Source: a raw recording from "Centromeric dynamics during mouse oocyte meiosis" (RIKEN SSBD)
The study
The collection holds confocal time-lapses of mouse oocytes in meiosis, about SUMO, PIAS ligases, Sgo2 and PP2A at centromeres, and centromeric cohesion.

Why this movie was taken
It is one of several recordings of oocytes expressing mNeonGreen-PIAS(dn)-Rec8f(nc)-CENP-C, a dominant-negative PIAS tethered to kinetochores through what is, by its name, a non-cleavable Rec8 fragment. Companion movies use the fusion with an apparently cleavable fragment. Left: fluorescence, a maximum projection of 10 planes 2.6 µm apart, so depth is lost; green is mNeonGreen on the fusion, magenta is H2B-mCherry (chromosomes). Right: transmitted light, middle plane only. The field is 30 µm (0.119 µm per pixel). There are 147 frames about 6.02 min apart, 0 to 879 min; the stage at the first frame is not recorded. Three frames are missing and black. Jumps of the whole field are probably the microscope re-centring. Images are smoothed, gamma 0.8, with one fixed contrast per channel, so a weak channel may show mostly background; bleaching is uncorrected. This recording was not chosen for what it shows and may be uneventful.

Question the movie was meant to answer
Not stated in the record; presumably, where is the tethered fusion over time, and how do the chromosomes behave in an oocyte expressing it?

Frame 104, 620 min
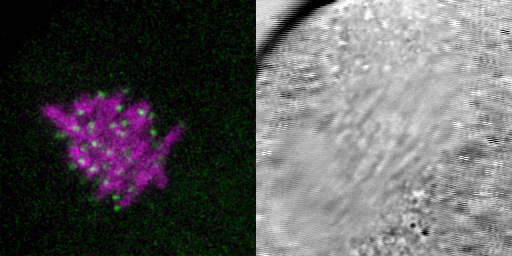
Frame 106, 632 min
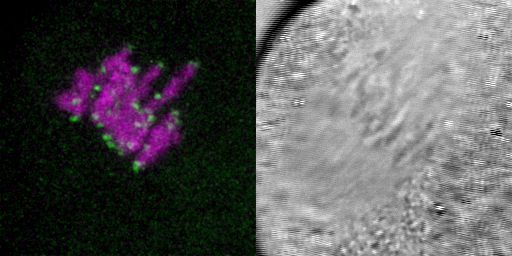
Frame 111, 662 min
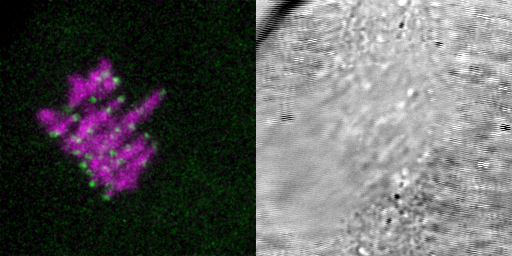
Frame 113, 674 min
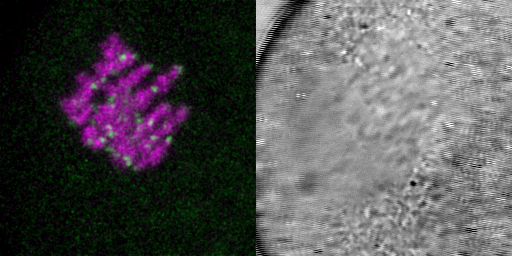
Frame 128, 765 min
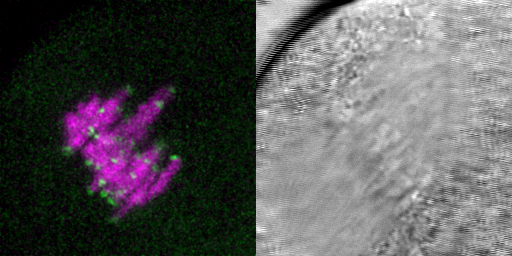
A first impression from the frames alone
The plate forms, tidies, then slowly comes apart with no anaphase to about 13 h after nuclear breakdown. Seen: the plate is neat around 446-542 min. It then broadens, becomes comb-like and splits into lanes along the spindle axis (632, 674, 825, 849, 879 min), and no gap ever crosses that axis. According to the notes, companion oocytes with the same fusion divide about 6-8 h after foci appear, so the fusion alone does not explain this outcome. Inference: alignment was reached and then lost, which differs from never aligning. It could reflect cohesion fatigue during a long arrest, attachments that keep breaking, DNA-damage signalling from light exposure, or blocked cohesin removal. The order of events matters: loosening from about 566 min begins near or after the time companions divide, so it may be a result of the delay and not its cause.

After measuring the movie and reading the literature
Egg cell's chromosomes line up, loosen, never divide
In one mouse egg cell out of six examined, the paired chromosomes lined up but never separated during about 13 hours, and they looked moderately less tidy from about 8 hours on, around when the slowest of the other five divided; part of that looseness may be only viewing angle.

Limits first. Without z-stacks, tilt and real scatter in this maximum projection cannot be separated, no reporter shows the checkpoint, securin or cyclin, and no other oocyte opened arrests, so neither the cause of the arrest nor plate loosening as its consequence could be tested.

This oocyte breaks down its nucleus, builds a bipolar spindle and brings its bivalents to a metaphase I plate, but does not enter anaphase before the film ends, 13.3 h after kinetochore foci appear. Mean chromatin density at the plate centre stays at or above its sides; the same measure drops to zero once homologues have parted in two companions. It is 1 non-dividing oocyte of 6, and 1 of 4 with this fusion: all five companions divide 5.8-8.1 h after foci.

The plate does tighten, to a minor-axis SD of 2.07 µm at frames 84-93, and looks looser afterwards, 2.67 then 2.9 µm. But this is mostly one step between frames 92 and 99, while the plate rotates; later drift is weak and the last frames narrow. The 'lanes' are gaps between neighbouring bivalents, present in the tidy plate and in companions. Companions enter anaphase from plates of overlapping width (2.20-3.23 µm), and two of five broaden beforehand. So the late plate is looser than this oocyte's own best, not clearly abnormal.

Projection could have produced much of it. Broadening is concentrated in the middle of the projected plate and the long axis does not change, as for a tilted disc. Axial correlation length falls about 9% from the tightest window, though not from the window before it, and less than in the visibly turning L5. Single bivalents protrude poleward by eye after the step, but smaller protrusions occur earlier and in companions. I favour a mixture, at about 0.5.

On order, broadening starts at 7.9-8.3 h, about when the slowest companion divides and after the other four. This fits the first reader's inference that loosening follows delay, but one oocyte cannot establish it. Cohesion fatigue is not favoured, since no lengthening or separation was found by an indirect measure.

The nearest paper opened is PMC1762334: PIASγ-depleted HeLa cells align, block, and then lose a few chromosomes from the plate. Scattering in long metaphase is known in human cells (PMC3149067). What remains new is one meiotic case without a demonstrated cause. The source paper was not found. An occasional arrested oocyte is common in such experiments (established knowledge), so interest is low.

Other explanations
(1) Mostly optical: the plate tilts during the rotation at frames 92-99 and stays oblique. For: abrupt onset with rotation, constant long axis, broadening mainly in central slices, similar broadening in 2 of 5 normally dividing companions, about 9% axial shortening relative to frames 88-93. Against: no shortening relative to frames 73-87, and single protruding bivalents. About 0.3.
(2) Cohesion fatigue. For: long metaphase causes scattering in cultured human cells (PMC3149067). Against: no growth in bivalent length, no univalent identified, not clearly progressive. The length measure is indirect and could miss a few. About 0.08.
(3) Attachment error or sustained checkpoint from local PIAS inhibition (compare PMC1762334). For: the sequence matches. Against: 3 of 3 same-fusion companions divide; no checkpoint reporter. About 0.12.
(4) Blocked cohesin removal by the non-cleavable fragment. Against: 3 of 3 same-fusion companions divide. About 0.03.
(5) Photodamage or a poor-quality oocyte as the cause of arrest. For: a single case. Against: companions with the same frame interval divide. Untestable; compatible with the best explanation.

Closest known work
Nearest opened: PMC1762334. PIASγ-depleted HeLa cells form normal plates, block in metaphase with an Aurora B/Mad2-dependent checkpoint, then a small number of chromosomes leave the plate for hours ('de-congressed'). Same: PIAS interference, alignment then partial loss in a long block. Different: mitosis, whole-cell depletion, repeated in many cells. What is left as new is only a single mouse oocyte in meiosis I with a similar sequence, with 3 of 3 same-fusion companions dividing, so no claim about PIAS follows.
PMC3149067 (opened, passages): five ways of prolonging metaphase in human cells lead to scattering by uncoordinated cohesion loss. Same: loosening follows delay. Different: sister chromatids separate there; here no separation is identified.
PMC3969274 (opened, passages): mouse oocytes with non-degradable cyclin B and Cdk1-resistant separase; no passage read matches the plate behaviour here.
PMC3492190 (abstract only): cohesion fatigue under APC/C inhibition. PMC8094117 (abstract only): yeast SUMOylation stabilises biorientation for timely anaphase.

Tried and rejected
Kinetochore-pair separation from focus pair-correlation: too noisy, small peaks at 3-6 µm in all windows, not used. Foci onset stands in for NEBD; the focus threshold fails for other5 (over 100 false spots), so its onset is read from frames and approximate. The edge/centre output of a check was cut off before other5's last windows and all of other8, so that test is not available for L41. Brightening H2B: Otsu thresholds were set per frame; widths do not track the steady brightness rise (0.35 to 0.63), since the step is abrupt and the last frames narrow; a small contribution cannot be excluded. Pure tilt: not excluded, only judged insufficient. Lanes as breakdown: rejected, lanes pre-exist. Black frames 94, 103, 120 were excluded; 94 falls inside the step but 93 and 95 bracket it. Companion plates shortly before anaphase overlap the loosened plate in width (minor SD, last five frames, 2.20-3.23 µm against 2.67-2.92 here), which weakens any claim that the late plate is abnormal.

